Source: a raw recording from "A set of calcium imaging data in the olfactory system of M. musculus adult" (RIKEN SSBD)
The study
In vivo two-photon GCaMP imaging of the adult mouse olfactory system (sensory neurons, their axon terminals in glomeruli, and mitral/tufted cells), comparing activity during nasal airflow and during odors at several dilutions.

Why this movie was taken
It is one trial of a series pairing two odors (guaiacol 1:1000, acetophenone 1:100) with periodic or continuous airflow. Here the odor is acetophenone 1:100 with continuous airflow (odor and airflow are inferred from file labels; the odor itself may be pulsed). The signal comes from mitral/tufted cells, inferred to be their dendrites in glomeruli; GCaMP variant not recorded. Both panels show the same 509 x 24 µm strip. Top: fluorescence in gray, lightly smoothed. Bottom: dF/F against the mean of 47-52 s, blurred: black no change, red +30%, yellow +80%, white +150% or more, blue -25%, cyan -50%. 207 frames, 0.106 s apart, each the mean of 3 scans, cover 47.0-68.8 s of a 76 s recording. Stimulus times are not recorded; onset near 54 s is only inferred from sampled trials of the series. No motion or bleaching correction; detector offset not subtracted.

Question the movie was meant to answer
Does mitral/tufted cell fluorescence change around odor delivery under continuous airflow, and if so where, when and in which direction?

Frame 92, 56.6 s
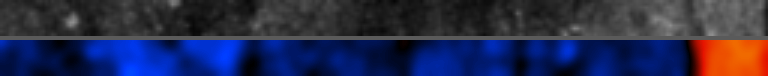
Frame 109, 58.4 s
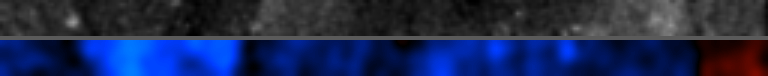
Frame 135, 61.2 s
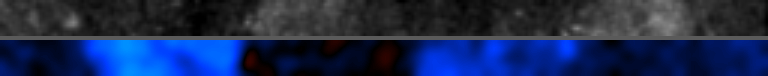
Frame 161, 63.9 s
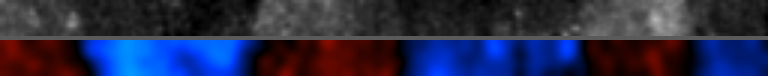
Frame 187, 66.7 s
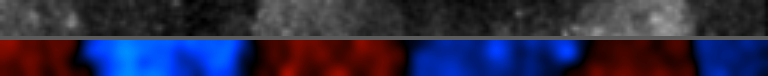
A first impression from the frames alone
Lasting suppression does not scale with preceding excitation: the strongest-driven territory dips least. Frames: end tufts exceed the display limit and fire for about 6 s, yet settle near -13%. Gap-side tufts peak near 100% for about 1 s and sink to about -25 to -33%. Mid-strip tufts are active for about 0.3 s and end near -10 to -17%. All three dips remain at 68.8 s. Depth therefore follows neither peak size nor firing time, which weakens a firing-triggered after-hyperpolarization or calcium-dependent explanation. Inference: dip depth may measure how much tonic, airflow-maintained drive each glomerulus had to lose. At this high odor concentration the sensory neurons may have entered depolarization block or deep adaptation, perhaps prolonged by odorant lingering in the mucus. Caution: the detector offset was not subtracted, and it compresses dips most in dim tissue such as the strip's end.

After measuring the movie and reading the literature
Strong odor erases airflow-driven glomerular activity for seconds
In one imaged strip, a strong acetophenone exposure left all five excited glomerular territories dark for about 8 seconds or more, and in the one trial that could test it their activity driven by nasal airflow vanished; excitation alone did not set this, because another odor excited two of them far more and left no dip.

First, what could not be tested or went against the claim. No sensory-axon recording, dilution series or no-airflow baseline of this strip was available, so cause and site are untested. Only one acetophenone movie has periodic airflow. And in the movie given, non-scaling rests on one unit: leaving out the strip's end, dip rank follows odor excitation exactly in the other 4 of 5 units, there and in its replicate. After plausible offset correction the strongest-driven unit ties with part of mid-strip instead of dipping least.

What is seen is still striking. Acetophenone leaves 5 of 5 excited units dark in 3 of 3 movies, while three unexcited neighbors dip slightly during odor and then brighten. The tissue does not move. Raw scan averaging cannot create this, because neighbors in the same frames behave oppositely; the excerpt's end makes the duration a lower bound.

Two comparisons separate the dip from excitation. First, guaiacol excites both mid-strip units about 16-19 times more by integral than acetophenone and leaves no dip, in 3 of 3 movies; gapA dips equally after both odors although guaiacol excites it twice as much. But gapB and end, 2 of 5 units, do dip more after the odor that excites them more. Excitation alone therefore does not set the dip, though it may contribute.

Second, under periodic airflow mid-strip beats with each artificial sniff and starts about twice as bright. Acetophenone abolishes the beat in 5 of 5 excited units and spares it in 3 of 3 neighbors, and mid-strip ends at or below the level reached from its lower steady-airflow baseline. Its percentage dip is thus -40% instead of -17%. After guaiacol mid-strip keeps beating. End levels drift downward over the three trials in all units, so the floor is approximate. The correlation of drop with starting level (0.87) is just what shuffled end levels give, and I no longer count it as evidence.

The best reading is loss of tonic and airflow-locked drive to a low floor, specific to the odor-glomerulus pair (about 80%). Sensory-neuron silence through block, adaptation or lingering odorant is an inference at about 50%, helped by glutamate imaging in which mitral/tufted suppression usually mirrors the input (PMC8059884). Inhibition inside the glomerulus remains a serious rival.

The nearest paper I opened, PMC8059884, shows coupling loss at high concentration during odor; PMC13066794 shows lasting post-odor inversion. What is left is erasure of airflow-locking beyond the odor response and its dissociation from excitation in two units. The likely source paper could not be opened and may plot this. All of it is one strip, five units, six trials.

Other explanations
1. After-hyperpolarization or calcium-dependent suppression scaled to firing. For: 4 of 5 units in 25 and 26; gapB and end across odors. Against: mid1 and mid2 in 3 of 3 guaiacol movies (about 16-19 times the mean integral, no dip); gapA equal dips; mid-strip in 27 has the smallest odor integral and the deepest dF/F dip; the end unit. About 10% as the general cause; it may contribute in single units.

2. Lasting inhibition inside the bulb (intraglomerular, presynaptic, lateral). For: unexcited neighbors dip 3-8% during acetophenone. Against broad lateral inhibition: neighbors rebound while excited units stay dark. Intraglomerular or presynaptic inhibition is not excluded and could be odor-specific. About 35%, alone or mixed.

3. Acetophenone as inhibitor or inverse agonist at mid-strip receptors. For: only a 0.3-0.4 s transient. Against: excitation at onset, and all five units show the dip. About 15% for mid-strip.

4. Among peripheral causes, depolarization block, deep adaptation and lingering odorant cannot be told apart here.

5. Artefact. Focus, motion or bleaching below 3% for the dip. Offset and clipping do change the ranking of units.

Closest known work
Nearest, opened: PMC8059884, glutamate imaging onto mitral/tufted dendrites. Same: odor- and glomerulus-specific adaptation, weaker inhalation coupling at higher concentration, suppressive calcium responses nearly always matched by less glutamate. Differs: during odor. Left as new: loss of airflow-locking that outlasts the odor response, and a dip dissociated from excitation by a second odor in the same glomerulus.
PMC13066794 (opened), OFF responses mirror ON responses and persist in mouse and locust. gapA, gapB, end and the rebounding neighbors fit it; mid-strip under guaiacol (strong ON, no dip) does not. Left as new: that exception and the airflow test.
PMC13116878 (opened), basal glomerular activity partly from airflow and sensory-neuron firing: supplies the drive, no post-odor erasure in passages read.
PMC11908152 (opened), non-monotonic mitral/tufted glomeruli explained by inhibition: supports rival 2.
PMC7335155 (opened), antagonism and inhibitory responses in sensory neurons: rival 3.
PMC12236928 and PMC5719977 (opened), no relevant passage found. PMC10904487 (opened), no mention of mechanosensation. PMC4672005 (abstract only).

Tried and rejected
- Motion or focus: at most 0.15 px. Bleaching: neighbors rise. Both rejected.
- 'Strongest dips least': rejected as stated after offset sweep and absolute drops.
- Drop versus pre-odor level as proof: withdrawn; equals the shuffle null. The within-unit column correlations (0.79 mid, 0.93 gap in 27) share that coupling plus brightness and are not relied on.
- Airflow oscillation as sole predictor between units: rejected, since the gap side dips most under continuous flow.
- Positive control for locking: the measure finds visible 1.67 Hz beating in 27 and 31; off-frequency amplitudes give its floor.
- Cross-movie scaling: five reference sets, mid1 conclusion unchanged.
- Recovery: gapA none by 68.8 s after acetophenone; mid1 and mid2 begin to (-0.17 to -0.14, -0.15 to -0.10); gapA partly after guaiacol in 29 (-0.33 to -0.19).
- Excerpting and averaging: 0.106 s frames sample a 0.6 s cycle 5.7 times, so 3-scan averaging cannot hide locking still seen in neighbors of the same frames. There is no projection in this strip scan (single plane, inferred). Excerpt ends at 68.8 s, so duration is a lower bound. Clipping at 1.5 understates the end peak only.
- Not run: sensory-axon movie, dilution series and no-airflow baseline (none offered for this strip); last two literature searches refused.

